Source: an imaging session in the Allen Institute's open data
# Gratings both excite and silence layer 2/3, and running tips the balance

A large, high-contrast grating ought to make primary visual cortex more active. Across the sampled cells, the average grating did so only while this mouse ran. When she sat still, some excitatory cells of layer 2/3 switched on and others switched off, so that slow gratings raised the total and fast ones lowered it. The orientation of the stripes could still be read from those cells on three trials out of four.

The two depths sampled, only about 90 µm apart, also behaved differently. The upper cells preferred coarser stripes and kept about half of their response at rest. The lower cells preferred finer stripes and kept about a sixth. The mouse's main rest fell between two long runs, so behavioural state can be told apart from the passage of time.

## The circuit and the experiment

Layer 2/3 pyramidal cells receive visual input largely through layer 4, combine it with local excitation, inhibition and feedback, and pass the result to other cortical areas. The layer is not uniform. Earlier work found that its lower cells get more input from layer 4, while its upper cells get a larger share from within the layer (Weiler et al., 2022, Cerebral Cortex).

The animal was a 130-day-old female whose Cux2-lineage excitatory neurons made the calcium indicator GCaMP6f. She was head-fixed on a disc, free to run, and had no task. Four sites in primary visual cortex were imaged for 68 minutes at about 11 frames per second. Each site had an upper plane, 160–170 µm deep, and a simultaneously scanned lower plane, 244–264 µm deep.

For ten minutes, small grating patches flashed across the screen to map receptive fields. Then came 1,500 large, presumably full-screen, drifting gratings, each lasting one second and followed by 1.25 seconds of grey. They combined four orientations (each drifting one way only), five stripe sizes (0.02 to 0.32 cycles per degree, coarse to fine) and five drift rates (1 to 15 Hz).

Of 733 cell bodies, 541 gave enough clean activity to study, 244 upper and 297 lower. Activity here means calcium transients, brief rises in fluorescence that probably reflect bursts more often than single spikes. The median cell produced just 41 in the whole session. Even during running, only about 11 of the 541 cells began a transient during an average grating.

Receptive fields could be mapped in 127 cells and clustered in a different part of the screen for each site. Some 305 cells (56%) distinguished among the gratings. Of these, 142 were also reliably more active during gratings than during grey, and I call them driven cells. All measurements below come from this one session; the mechanisms are interpretations.

## 1. Running adds an opening burst and shifts the layer toward excitation

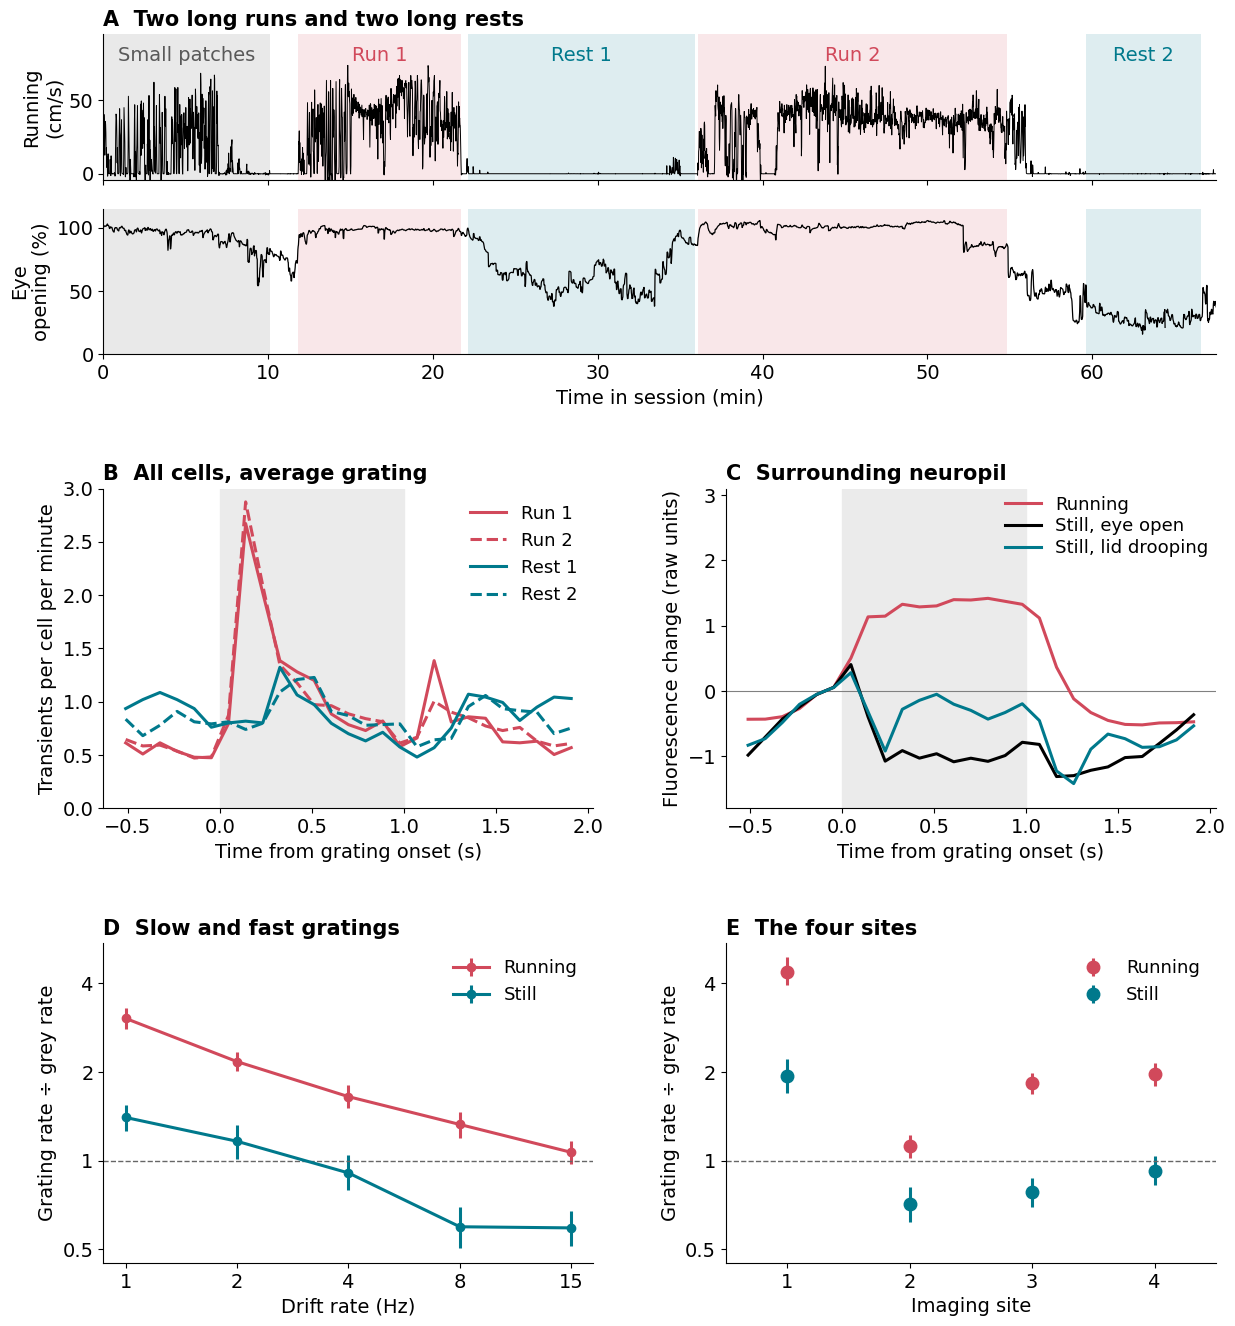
The mouse ran at an average of 38 cm/s from about minute 12 to 22 and from minute 36 to 55 (panel A). When she was still, her pupil shrank to less than a third of its running area and her eyelid gradually drooped. Her eye narrowed sharply at minute 55, so the main comparisons use the 682 running trials and 461 still trials before that point.

During running, the cells produced 0.66 transients each per minute on the grey screen. Between 80 and 280 ms after a grating appeared, that rate rose 3.3-fold (95% interval 3.0–3.6). The burst was nearly identical in the two runs (panel B). Over the full second, the rate was 1.8 times the grey-screen level.

At rest the cells began somewhat more transients on grey, 0.87 per minute, and the average grating brought no burst. The early rate was 0.92 times the grey level, and the rate over the full second was 0.88 times (1.03 in the final rest). The neuropil, the mesh of axons and dendrites around the cell bodies, brightened at grating onset during running. At rest it dimmed within about 200 ms, and dipped again when the grating ended (panel C).

The drooping lid does not explain this. On 121 still trials with the eye open, the burst was equally absent (0.95 times the grey level) and the neuropil still dimmed. Nor did the change require long drowsiness, because the burst was already gone on trials within 20 seconds of the last running.

The flat average at rest hides opposite effects. Gratings drifting at 1 Hz raised the rate to 1.4 times the grey level, while those at 8–15 Hz cut it to 0.6 times (panel D). During running the same gratings gave 3.0 and 1.2 times. The sites differed too (panel E). One nearly doubled its rate even at rest, while the other three fell to 0.7–0.9 times. The constant feature was that running roughly doubled the ratio of grating to grey activity, at every drift rate and every site.

Running is well known to increase visual responses, and it also raises the activity of all three major classes of inhibitory neuron during visual stimulation (Pakan et al., 2016, eLife). A plausible mechanism is that at rest a grating recruits about enough inhibition to cancel its own excitation, except in the few cells it suits best. During running, stronger thalamic drive and neuromodulatory input would let more cells cross threshold.

## 2. A fifth of the cells are silenced, most deeply by fast gratings

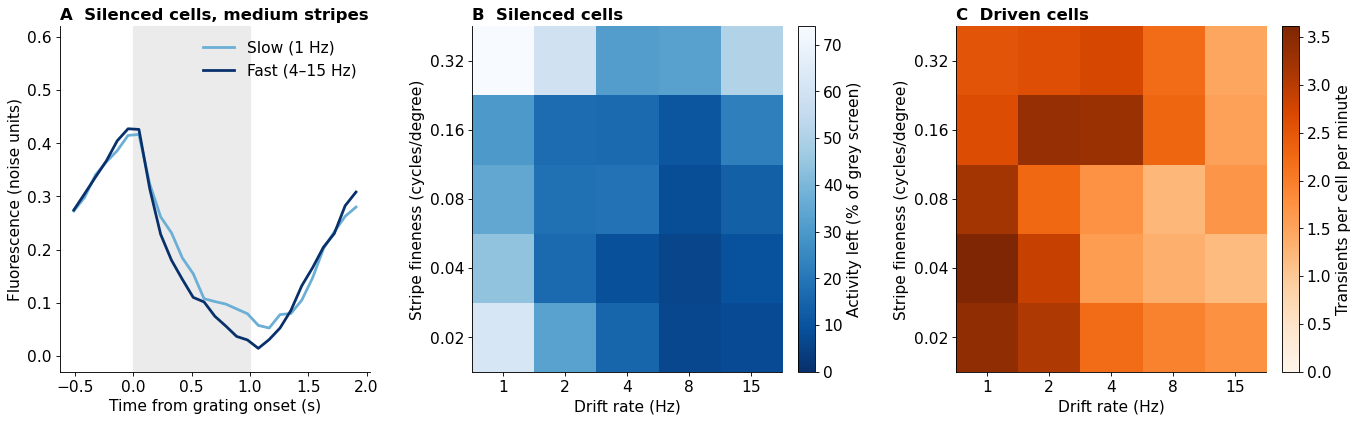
The total can fall because gratings also turn cells off. In all, 101 cells (19%) were reliably less active during gratings than during grey. They were about equally common at the two depths, scarcest at the site that gratings excited even at rest, and supplied nearly half of all grey-screen transients. Their fluorescence began to fall within about 200 ms of grating onset and recovered over the following grey interval (panel A). Silenced cells picked out on half of the trials dropped to 25% of their grey-screen rate on the other half.

Silencing occurred in both states, but the balance changed. During running, excited cells outnumbered suppressed ones by about three to one. At rest the two groups were about equal, at roughly 60 cells each.

If these cells were simply inhibited in proportion to their neighbours' activity, the gratings that excite the layer most should silence them most. The pattern ran the other way (panels B and C). Medium stripes, 0.04 to 0.16 cycles per degree, drifting at 1 Hz drove the driven cells to 3.2 transients per minute and left the silenced cells with 36% of their grey-screen rate. The same stripes at 4–15 Hz gave the driven cells only 1.8 transients per minute, yet left the silenced cells with just 13%. Across all 25 combinations of stripe size and drift rate, the silenced cells tended to be more active when the rest of the population was more active (rank correlation 0.7).

Fast gratings are therefore far from invisible to this layer, although they excite it weakly. In anaesthetised mice, cortex is known to favour lower drift rates than the thalamus that feeds it (Camillo et al., 2020, Frontiers in Neuroscience). My guess is that feedforward inhibitory cells follow the thalamic signal at all rates, while only slow gratings bring enough excitation to offset part of that inhibition. Alternatively, the silenced cells may lose input from neurons that are themselves suppressed by contrast. Calcium signals from excitatory cells cannot separate these possibilities.

## 3. Lower cells prefer finer stripes

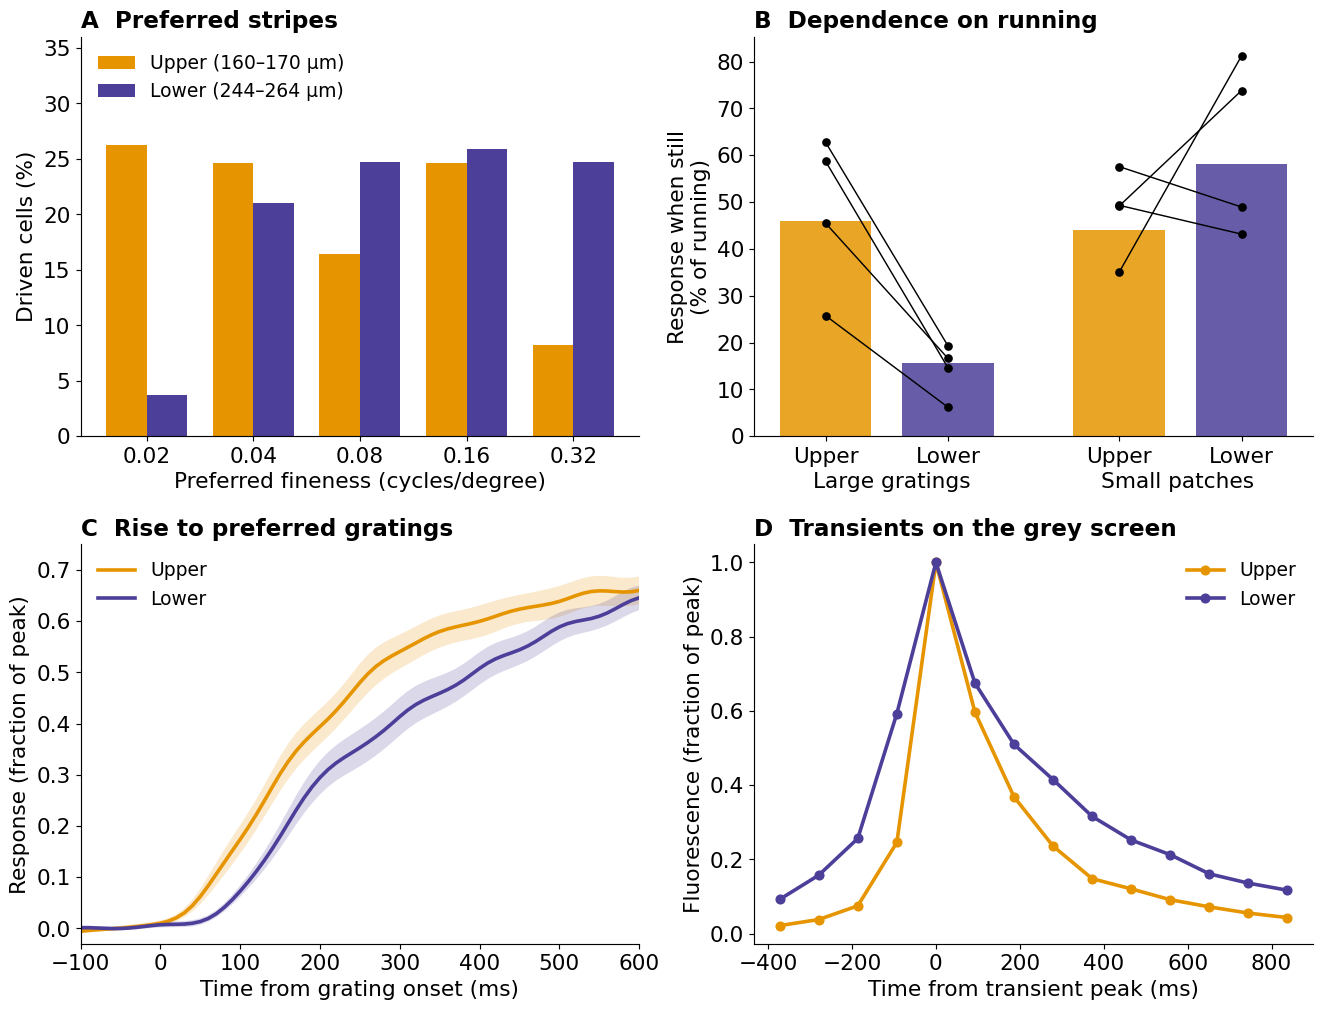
Among driven cells, the average preferred stripe size was 0.06 cycles per degree in the upper planes and 0.11 in the lower planes, a difference of 0.8 octave (panel A; p = 0.0003). The coarsest grating was the favourite of 16 of 61 upper cells but only 3 of 81 lower cells. The finest was the favourite of 5 upper cells and 20 lower cells.

The shift had the same direction at all four sites, and it appeared separately in running and still trials. Preferred drift rate did not differ with depth. At both depths the slowest rate, 1 Hz, was the commonest favourite, chosen by about a third of driven cells.

Lower cells, with more direct layer 4 input, may inherit small receptive-field subregions that resolve fine stripes. Upper cells, which pool more input from within the layer, may lose some of that detail. This session did not measure connections, so that link is conjecture.

## 4. Lower cells lose most of their response to large gratings at rest

At rest, the median upper driven cell kept 46% of its running response to its preferred gratings. The median lower cell kept 16% (panel B, where each line joins the two depths of one site; p = 0.0001). Upper cells kept 26–63% depending on the site, and lower cells 6–19%. A typical upper cell answered its best grating with a transient on about two-thirds of running trials and two-fifths of still trials. A typical lower cell did so on 45% and little more than 10%.

One might suspect that a half-closed eye blurs the fine stripes that lower cells like. But the gap between depths persisted with the eye open, and it held among cells preferring the same stripe size. Cell brightness and transient size did not account for it either. The lower cells' responses also returned in full during the second run, which rules out fading of the indicator.

Two results limit this finding. In the final rest, with the eye mostly shut, upper cells too fell to about a fifth of their running response and the gap was unclear. And with the small patches, lower cells were no more dependent on running than upper cells. They kept 58% of their response when still, against 44% for upper cells, a difference within chance. Lower cells are thus quite able to respond in a stationary mouse.

Stimulus size may be the reason. Of the 127 cells picked out by their patch responses, 89% responded more to a well-placed patch than to large gratings of the same stripe size shown during running, though only about half of the driven cells did. Suppression by a large surround is known to be stronger in stationary mice and to relax during locomotion (Ayaz et al., 2013, Current Biology). Lower cells may be especially subject to this state-dependent suppression. However, the patches came first, involved a largely different set of cells, and coincided with shorter rests, so size is only one candidate.

## 5. Upper cells brighten first, but may not fire first

Signals that climb from layer 4 should reach the lower cells first. The fluorescence showed the opposite order (panel C). During running, upper cells reached a quarter of their peak response at a median of 150 ms and lower cells at 200 ms, with upper cells leading at every site. The patches gave the same order, with half-rise times of 130 and 200 ms. Since the two depths were scanned simultaneously, scan order cannot produce the lag.

Individual cells also kept a fairly consistent place in the sequence. The central 80% of rise times spanned about 100 to 420 ms, and cells that were early in the first run tended to be early in the second (rank correlation 0.56, 98 cells).

However, lower cells had slower transients even on the grey screen (panel D). These rose more gradually and took about 200 ms to fall by half, against 130 ms in upper cells. Allowing for each cell's decay speed did not remove the visual lag, but a slower rise could still create it. Lower cells may fire longer bursts that build gradually, or they may buffer calcium differently. The secure result is that the two depths have different calcium time courses. The order of their first spikes remains unknown.

## 6. Preferences are narrow and survive both time and rest

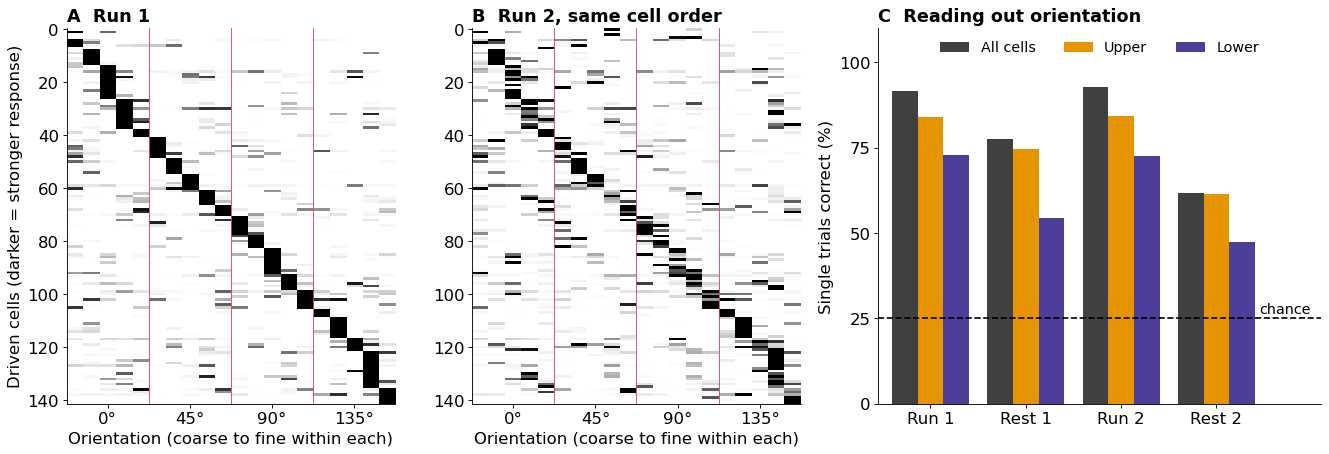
Driven cells were about as particular about stripe size as about orientation. On trials not used to choose its favourite, the median cell kept 8% of its response when the grating was turned by 45°, and 11% when stripe size was doubled or halved. It kept 67% when drift rate was doubled or halved. Including fluorescence changes too small to count as transients raises the first two figures to about 20%, but the cells clearly cared more about the pattern than about how fast it moved.

These preferences showed no measurable drift between the two runs, whose midpoints were 29 minutes apart (panels A and B). A cell's responses across the gratings correlated at a median of 0.63 between runs. Dividing the same trials at random, regardless of time, gave 0.65. In both comparisons, 74% of cells kept the same best orientation. Among the 47 tuned cells excited in both states, 77% preferred the same stripe size running and still, and 70% the same orientation.

Because the right cells still fired, the resting population stayed informative. A linear readout tested on held-out trials identified the orientation on 92% of running trials and 76% of still trials, where chance is 25%. A readout trained only during running scored 72% at rest. The upper cells alone went from 84% during running to 72% at rest, while the more numerous lower cells went from 73% to 54%. Panel C shows the same pattern in each run and rest. This is what one would expect if fixed connections set each cell's preference and state sets how often it is expressed.

## 7. The driven cells adapt very little

The opening burst did not mean that the responding cells quickly gave up. During running, 72% of the 112 cells with measurable time courses reached peak fluorescence in the last 300 ms of a preferred grating or just after it. Calcium accumulation contributes to this, but the indicator decays too quickly for an onset burst alone to explain it.

One grating also did not weaken the response to the next. When the preceding grating had the same orientation and a similar stripe size, responses were 109% of their usual size (95% interval 95–125%). One second of stimulation followed by 1.25 seconds of grey is probably too little to leave synapses depressed.

The summed response in the second run was 91% of that in the first. The median upper cell fell to 84%, mainly at two sites, and the median lower cell rose to 113%. Within running, responses were about a fifth larger when the pupil was widest than when it was narrowest. All of these changes were small beside the effect of stopping.

## 8. A few quiet cells became active after the eye narrowed

At minute 55 the mouse's eye abruptly narrowed, and the pupil became hard to track for about four minutes. Sixteen cells, spread over several sites, produced more than half of their activity for the entire grating period in this one episode, with transients weighted by size. No earlier stretch of equal length held more than a handful of such cells. They were almost never driven cells, and their transients mostly had the normal sharp rise and slower fall. Most joined in only after she stopped running, about a minute into the episode.

The cause is unknown. Fluid or the lid may have crossed the pupil and created a visual stimulus that the screen never supplied, or the cells may have been responding to discomfort or to the end of a long run. This single event, noticed after the fact, suggests that some quiet cells are healthy neurons whose preferred input rarely occurs. In the final rest, with the eye measured at little more than a quarter open, the population still conveyed orientation on 62% of trials.

## How far this goes

This is one mouse, and the four sites share her behaviour. Running and arousal changed together and cannot be fully separated. The two depths were imaged by separate beams and lower cells gave larger signals, so optics may contribute to their differences. The recording carried a strong instrumental ripple, unrelated to the stimuli, which was removed; the depth differences in stripe preference and running dependence were also present with it left in. Isolated spikes were probably missed, so all totals refer to detectable transients.

Within those limits, layer 2/3 signalled a grating in two ways. A few narrowly tuned cells turned on, and many of the cells that had been active on the grey screen turned off. Slow drift and running each tipped the balance toward excitation, and running mattered most for the lower cells.

